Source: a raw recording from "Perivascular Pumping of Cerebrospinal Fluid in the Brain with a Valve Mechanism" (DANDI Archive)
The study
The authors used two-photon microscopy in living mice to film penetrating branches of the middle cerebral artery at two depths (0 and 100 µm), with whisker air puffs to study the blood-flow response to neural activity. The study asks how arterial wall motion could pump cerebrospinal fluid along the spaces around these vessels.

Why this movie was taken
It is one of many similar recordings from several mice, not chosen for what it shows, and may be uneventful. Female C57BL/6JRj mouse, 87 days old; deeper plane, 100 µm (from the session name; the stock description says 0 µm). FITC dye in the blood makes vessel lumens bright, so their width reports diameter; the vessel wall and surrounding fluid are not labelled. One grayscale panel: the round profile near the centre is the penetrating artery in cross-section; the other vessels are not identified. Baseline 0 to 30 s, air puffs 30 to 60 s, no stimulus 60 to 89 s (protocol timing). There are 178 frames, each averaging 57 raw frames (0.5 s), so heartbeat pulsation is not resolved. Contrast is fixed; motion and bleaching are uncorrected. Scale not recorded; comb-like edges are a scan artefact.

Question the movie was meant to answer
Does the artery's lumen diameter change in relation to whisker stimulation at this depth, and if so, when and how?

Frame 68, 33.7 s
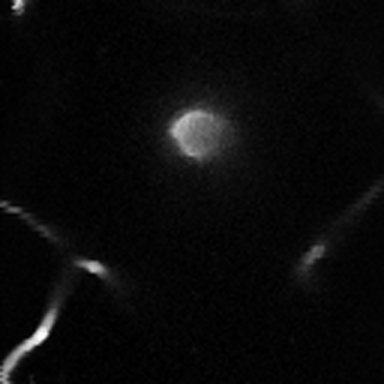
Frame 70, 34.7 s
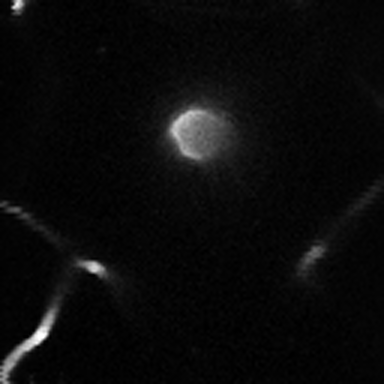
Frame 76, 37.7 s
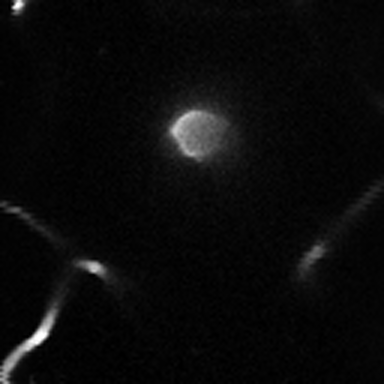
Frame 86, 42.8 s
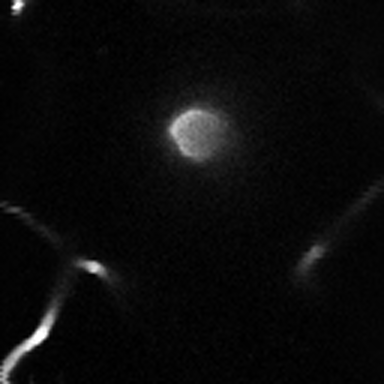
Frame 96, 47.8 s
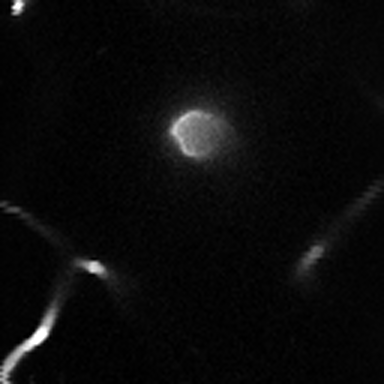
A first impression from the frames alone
Four discrete dilations that grow, spread apart, outlast the puffs by one cycle and then stop. In the frames the lumen peaks near 34.7, 43.3, 52.3 and 62.9 s at about 14, 14, 18 and 19% above late baseline. The intervals lengthen (about 8.6, 9.0 and 10.6 s). The largest peak comes about 3 s after the scheduled end of the puffs, and no fifth follows in about 26 s. The 15 s before the puffs are flat to about 1%. A plain sustained response would give one peak and a plateau. Ongoing spontaneous vasomotion near 0.1 Hz should appear before and after. Inference: stimulation or arousal may push the smooth muscle into a transient oscillatory state that ends when the drive decays. Alternatives are a patterned puff train, bouts of movement or arousal, or a chance spontaneous bout. One trial cannot separate them.

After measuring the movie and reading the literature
One mouse's artery re-dilates repeatedly during whisker puffs
In both recordings opened from one mouse, a penetrating brain artery widened four separate times, about nine seconds apart, around a 30-second period of whisker air puffs, while single recordings from four other mice showed only one or two such widenings; what causes the repeats is untested.

What cannot be tested comes first: the record holds no exact puff times, behaviour, anaesthesia state or sham trials, so the cause of the repeats is open.

The artery does widen in four separate steps. Half-maximum area peaks at 35.5, 44.0, 52.6 and 63.1 s, 13 to 19% above a baseline that varies by 0.7%. All axes widen, several thresholds agree, and lumen brightness is steady. Surrounding vessels shift slightly and blur with each dilation, which fits pushed tissue, though some focus change is possible. Half-second averaging cannot create such changes, and the clip is nearly the whole recording.

The most useful test was the second recording of the same mouse, at the surface: again four, at 35.0, 45.5, 54.1 and 62.6 s. Single recordings of four other mice show one or two by 66 s. Four dilations thus occur in 2 of 2 recordings of mouse 313 and 0 of 4 others; by shuffling, that pairing would arise once in 15.

Three parts of the first account fall away. In the second recording the peaks are level and the intervals shorten. The last dilation begins 28 s after the first, so with the same response delay it belongs to the stimulated period.

The first dilation is closely timed across six recordings (half-rise SD 0.26 s), whereas later ones scatter by seconds. That speaks against one puff timetable, but not decisively. When all 15 pairs are compared fairly, 313's pair is the most alike at zero lag (0.59), yet with a 2 s shift allowed, mice 312 and 309 match better (0.93 against 0.68). Shared outside timing therefore remains possible. Large rises cluster in the stimulation period, 14 of 16, against chance vasomotion; the exceptions are a late event in mouse 309 and an early rise in the main movie.

Bouts of whisking or arousal also remain. Surround images show no motion burst at onsets, but a positive control shows that a one-pixel movement is detected only if it lasts about half a frame or more.

The nearest paper opened reports temporary vasomotion around 0.14 Hz linked to maintained visual stimulation in cat thalamus, shown after stimulus end. In awake mice, 30 s whisker puffs give a two-phase arteriole response. What is left as new is four full dilations of a mouse penetrating artery during one stimulus, in one mouse. The source paper could not be opened and may plot it. Repeated dilation could move perivascular fluid several times per stimulus, but no fluid was imaged.

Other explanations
1. Re-triggered whisking, movement or arousal: about 28%. For: sharp rise and slow decay; variable number; events outside the puffs (309 at ~84 s; ~6% rise at ~3 s in the main movie; rise before 30 s in the other 313 movie); locomotion alters evoked responses (PMC9010417). Against, weakly: surround frame difference near onsets is at most 1.35, within the 95th percentile of random windows (1.64 and 1.38). The positive control detects a displacement of 1 native px only if it lasts about half a frame or more, and 3 native px only if about 0.1 s or more, so briefer movement, and whisking or arousal without brain motion, would be missed.
2. A patterned or interrupted puff train, shared or specific to 313: about 22%. For: 312 and 309 re-dilate with similar timing (r 0.93 after a shift) and 313 repeats at similar times; exact puff times are not in the record. Against: later rises scatter by 1-3 s or more while the first scatters by 0.26 s; 310 has one response and 312/309 lack the ~44 s event.
3. Chance spontaneous vasomotion: about 7%. Against: both 313 recordings, clustering in the stimulus period. No rest recording to set its rate.
4. Motion, focus, averaging, bleaching or threshold artefact: about 3%. Against: all axes, four thresholds, steady lumen. For: coupled surround shift and sharpness change in the main movie.

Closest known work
NEAREST: PMC3235153 (opened), cat visual thalamus, oxyhaemoglobin: the abstract says maintained sensory stimulation evokes vasomotion lasting ~30 s in some non-oscillatory periods; in Results the oscillation (around 0.14 Hz) follows the END of stimulation, lasts ~40 s, and appears in two consecutive recordings. Same: stimulus-related temporary ~0.1 Hz bout from a quiet baseline, repeatable in an animal. Left as new: direct lumen diameter of a mouse penetrating artery, bout during rather than after the stimulus, in one mouse.
PMC9780254 (opened passages), awake mouse barrel cortex arterioles: 30 s air puffs give an early then a larger late phase; smooth muscle Ca2+ falls at ~2.5 s and again at 20-30 s. Same: stimulus, duration, more than one peak; resembles 312 and 309. Different: two phases, not four separate dilations at ~9 s.
PMC11023696 (opened passages): spontaneous vasomotion in short phases; entrainment at a 0.25 Hz visual stimulus after training.
PMC12715225 (opened passages): ~0.1 Hz vasomotion in anaesthetised rats without clear spiking correlate; not stimulus-triggered.
PMC9010417 (opened passages): locomotion alters whisker-evoked haemodynamics; supports rival 1.
PMC12096159 and PMC9941497 (opened passages): background on vasomotion in ageing and sleep.

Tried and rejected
A check used a mislocated centre and gave a false trace; redone in a check. The first registration script failed; repeated with a least-squares shift. Growth and lengthening intervals: do not repeat. Outlasting the puffs by a cycle: not supported after latency correction. My first comparison of 313 with other mice used a lagged r for 313 and zero lag for the rest, which was unfair; redone for all 15 pairs in a check, where a between-mouse pair exceeds 313 once lag is allowed, so the claim of animal-specific traces was withdrawn and only the count is kept. Motion positive control run in a check: sensitivity is limited. Strict phase setting: not shown with two trials.

